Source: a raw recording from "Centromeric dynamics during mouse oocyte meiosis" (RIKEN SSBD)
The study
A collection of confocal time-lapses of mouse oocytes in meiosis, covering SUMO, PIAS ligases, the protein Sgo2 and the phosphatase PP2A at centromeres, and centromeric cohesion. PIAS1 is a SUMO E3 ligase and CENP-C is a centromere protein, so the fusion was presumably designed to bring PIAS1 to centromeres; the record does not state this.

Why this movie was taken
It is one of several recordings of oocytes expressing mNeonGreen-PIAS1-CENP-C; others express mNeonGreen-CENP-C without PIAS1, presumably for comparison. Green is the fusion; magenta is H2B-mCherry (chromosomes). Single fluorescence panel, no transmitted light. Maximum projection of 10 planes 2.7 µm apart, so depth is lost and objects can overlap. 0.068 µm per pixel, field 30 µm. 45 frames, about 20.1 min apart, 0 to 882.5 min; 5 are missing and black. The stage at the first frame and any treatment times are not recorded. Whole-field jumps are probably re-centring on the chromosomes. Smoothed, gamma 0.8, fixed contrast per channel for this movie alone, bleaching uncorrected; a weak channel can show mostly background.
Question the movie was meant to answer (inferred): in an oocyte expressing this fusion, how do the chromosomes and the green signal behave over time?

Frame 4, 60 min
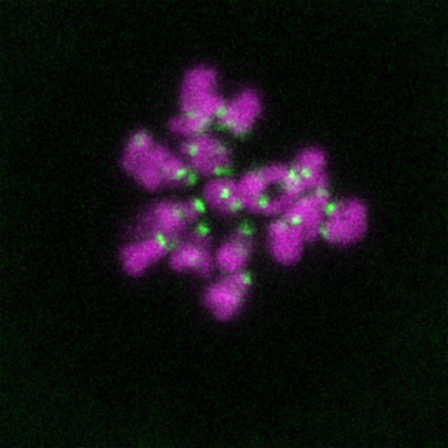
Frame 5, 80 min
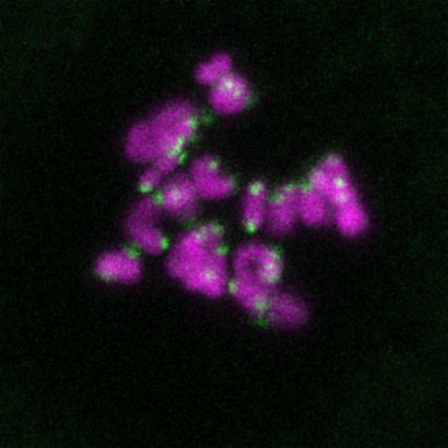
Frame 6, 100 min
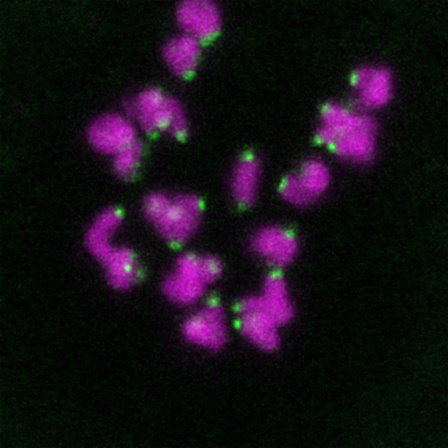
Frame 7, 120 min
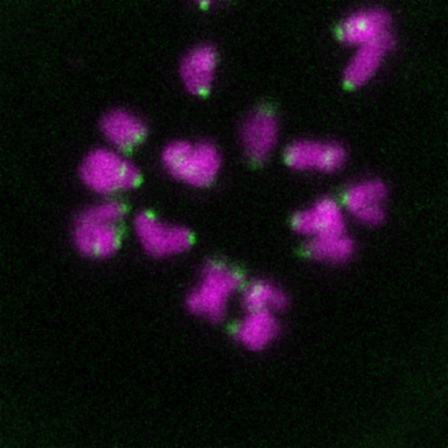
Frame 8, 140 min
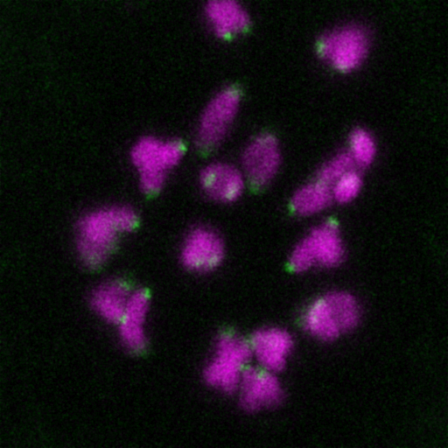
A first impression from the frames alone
The PIAS1-CENP-C fusion leaves centromeres progressively while its cytoplasmic pool stays. Seen: fusion foci are strong at 40-60 min, clear at bivalent tips at 100-160 min, faint by 361 min and near the noise at 481-562 min. Over the same period H2B-mCherry stays strong and the faint cytoplasmic haze does not visibly fall. Simple bleaching should dim both fusion pools, although a haze refilled from outside the imaged field would resist bleaching better than slowly exchanging centromeric molecules. Earlier notes recorded brighter retained foci in CENP-C-only oocytes. Inference: local SUMO transfer could evict the fusion or remove its docking sites, Cdk1-dependent changes could weaken its binding, or the initial molecules could be bleached and not replaced because new loading is slow.

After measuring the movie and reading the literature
PIAS1-tagged CENP-C fades from centromeres; CENP-C stays
In 3 of 3 mouse oocytes measured, a centromere protein fused to the SUMO ligase PIAS1 lost about half to three quarters of its brightness at centromeres before the chromosomes separated, while in 3 of 3 oocytes with the same protein lacking PIAS1 it lost a quarter at most; the cause is untested.

CENP-C anchors the kinetochore to centromeric chromatin. Here it is fused to the SUMO ligase PIAS1. The first reader saw the fusion fade from centromeres while a cytoplasmic haze remained.

What cannot be tested comes first. Laser dose is not recorded, and there is no ligase-dead fusion, FRAP, sparsely imaged oocyte or SUMO stain. The cause is therefore open.

The fading is real in this oocyte. Net focus brightness falls from 68 at 100 min to 18 at 281 min and 8 at 441 min, before homologues separate, while the H2B signal is stable. Foci are dim rather than gone until about 540 min.

The key comparison is CENP-C without PIAS1. At 340-445 min, 3 of 3 PIAS1 oocytes keep 0.24, 0.33 and 0.49 of their earlier focus signal; 3 of 3 CENP-C oocytes keep 0.88, 0.93 and 0.76. Some early foci are clipped in the controls and in L3, so I repeated this with unclipped foci: 0.24, 0.33 and 0.60 against 0.92, 1.01 and 0.96. Alignment to nuclear envelope breakdown gives the same split. One test went the other way: a harsh artificial clip removes the fading in L3, the weakest case, though not in the other two. Each session holds both constructs, but only 2 v 1 and 1 v 2. Uniform bleaching is unlikely if doses matched within a session.

The haze is a poor witness. It does not fall before 562 min, but it rises with both constructs in one session and is nearly flat with both in the other. It may be autofluorescence.

A better sign of surviving fusion is anaphase. Green on whole chromosomes decays through meiosis I, then returns: 0.07 to 0.63 of its prometaphase ratio here and to 1.15 in L24. CENP-C-only L16 and L18 do the same. So the fusion is not all destroyed or bleached. L3 could not be measured.

I infer that PIAS1 makes the fusion's hold on centromeres less durable, or its replacement poorer. SUMO transfer, steric weakening and bleaching without replacement all remain. SENP6 loss hyper-SUMOylates CENP-C and strips it from centromeres in cycling cells (PMC6981222), which makes the first plausible, not shown. What is left as new is the time course in living oocytes.

The record contains no analysis. The probable paper, Ding et al. 2018, was identified through a citation but could not be opened. The practical value: centromeric ligase dose may be much lower by the meiosis I-II transition than at the start.

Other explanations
1. Bleaching alone, equal for all: about 7%. Against: 3 of 3 CENP-C-only oocytes keep 0.76-0.93. Half-lives in exposures also differ between the PIAS oocytes (6.6, 8.6, 14.1). For: the laser dose is unrecorded, and clipped early foci make the control and L3 numbers softer.
2. Bleaching plus no reloading of the PIAS fusion while CENP-C-only is replenished by synthesis: about 25%. For: expression unmeasured, and green at anaphase shows available fluorescent fusion but not centromere exchange. Against: CENP-C is reported largely immobile in mitosis in DT40 cells (I_max 0.62), which makes strong replenishment less expected.
3. Bulky PIAS1 weakens centromere binding regardless of SUMO, or loses to endogenous CENP-C: about 30%. Fits everything measured.
4. SUMO transfer evicts the fusion or loosens the inner kinetochore: about 30%. For: SENP6 loss hyper-SUMOylates CENP-C and removes it from centromeres without lowering its cellular level. Against: cycling cells; no SUMO imaged here.
5. SUMO-targeted degradation: contributor, about 10-15%. For: PIAS1 is an RNF4 target (abstract only). Against: anaphase recoating in L28 and L24 excludes complete loss.
6. Cdk1-dependent weakening common to all CENP-C: about 5% for foci, as CENP-C-only foci stay; better candidate for the chromosome-wide pool.
7. Focus, depth, display scale or clipping producing the whole difference: about 5%. H2B stable; unsaturated foci alone still separate the groups, 0.24-0.60 v 0.92-1.01. Shares overlap where mechanisms can act together.

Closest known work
Nearest opened: PMC6981222 (passages read): loss of the SUMO protease SENP6 hyper-SUMOylates CENP-C and CENP-I and depletes CENP-C from centromeres without changing its cellular level. Same: excess SUMO linked to CENP-C loss. Differs: cycling human cells, endogenous CENP-C, no PIAS fusion, no meiosis. Left as new: time course of a PIAS1-CENP-C fusion fading in living oocytes of meiosis I against CENP-C alone, with chromosome-wide return at anaphase; not a demonstration of SUMO as cause.
PMC6726658 (passages read): SENP6 knockdown depletes CENP-C and other inner kinetochore proteins from chromatin; same differences.
PMC8942963 (passages read): CENP-C mobile in interphase, largely immobile in mitosis in DT40; fits retained CENP-C-only foci; no PIAS fusion, no oocytes.
PMC12436617 (passages read): cites Ding 2018 for SUMO and PIAS in cohesion after anaphase I; no passage seen on the fusion's intensity.
PMC9194678 (passages read): SUMO and PML in mouse oocytes; no passage seen on this.
PMC5703878 (opened, no matching passage; abstract): PIAS1 is an RNF4 target.
PMC10721191, PMC13679647 (not opened; abstracts): CENP-C in fly prophase oocytes and in aged mouse oocytes; no SUMO ligase fusion.

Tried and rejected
Could the processing make it? The maximum projection keeps the brightest plane, so small depth changes matter little, but planes 2.7 µm apart can miss focus peaks; H2B stability argues against a general loss. Fixed contrast with 8-bit clipping biases early foci low, which hides fading: median saturated foci of 30 in the early window are L28 0, L24 0, L3 6.5, L4 9, L16 12, L18 6. Controls are thus favoured in the raw ratios; using unsaturated foci only, or the 165-300 min reference, keeps the gap (PIAS 0.24-0.60 and 0.36-0.52; CENP-C 0.92-1.01 and 0.88-1.00), but the 110-unit clip test abolishes L3's fading. Missing frames: L28 lacks 181-261 min; L4 lacks half its frames. Five filter and gamma settings agree.
Rejected: haze as read-out of soluble fusion (follows session). Post-anaphase focus values not interpreted: L16 CENP-C foci also drop from 70 to about 30 around anaphase, so late loss there is not PIAS-specific. Automatic anaphase rebound in L3 unusable, flat at 0.10-0.19, because two chromosome sets share the mask; green seen by eye in frames 34-36. First run gave no output, repeated.

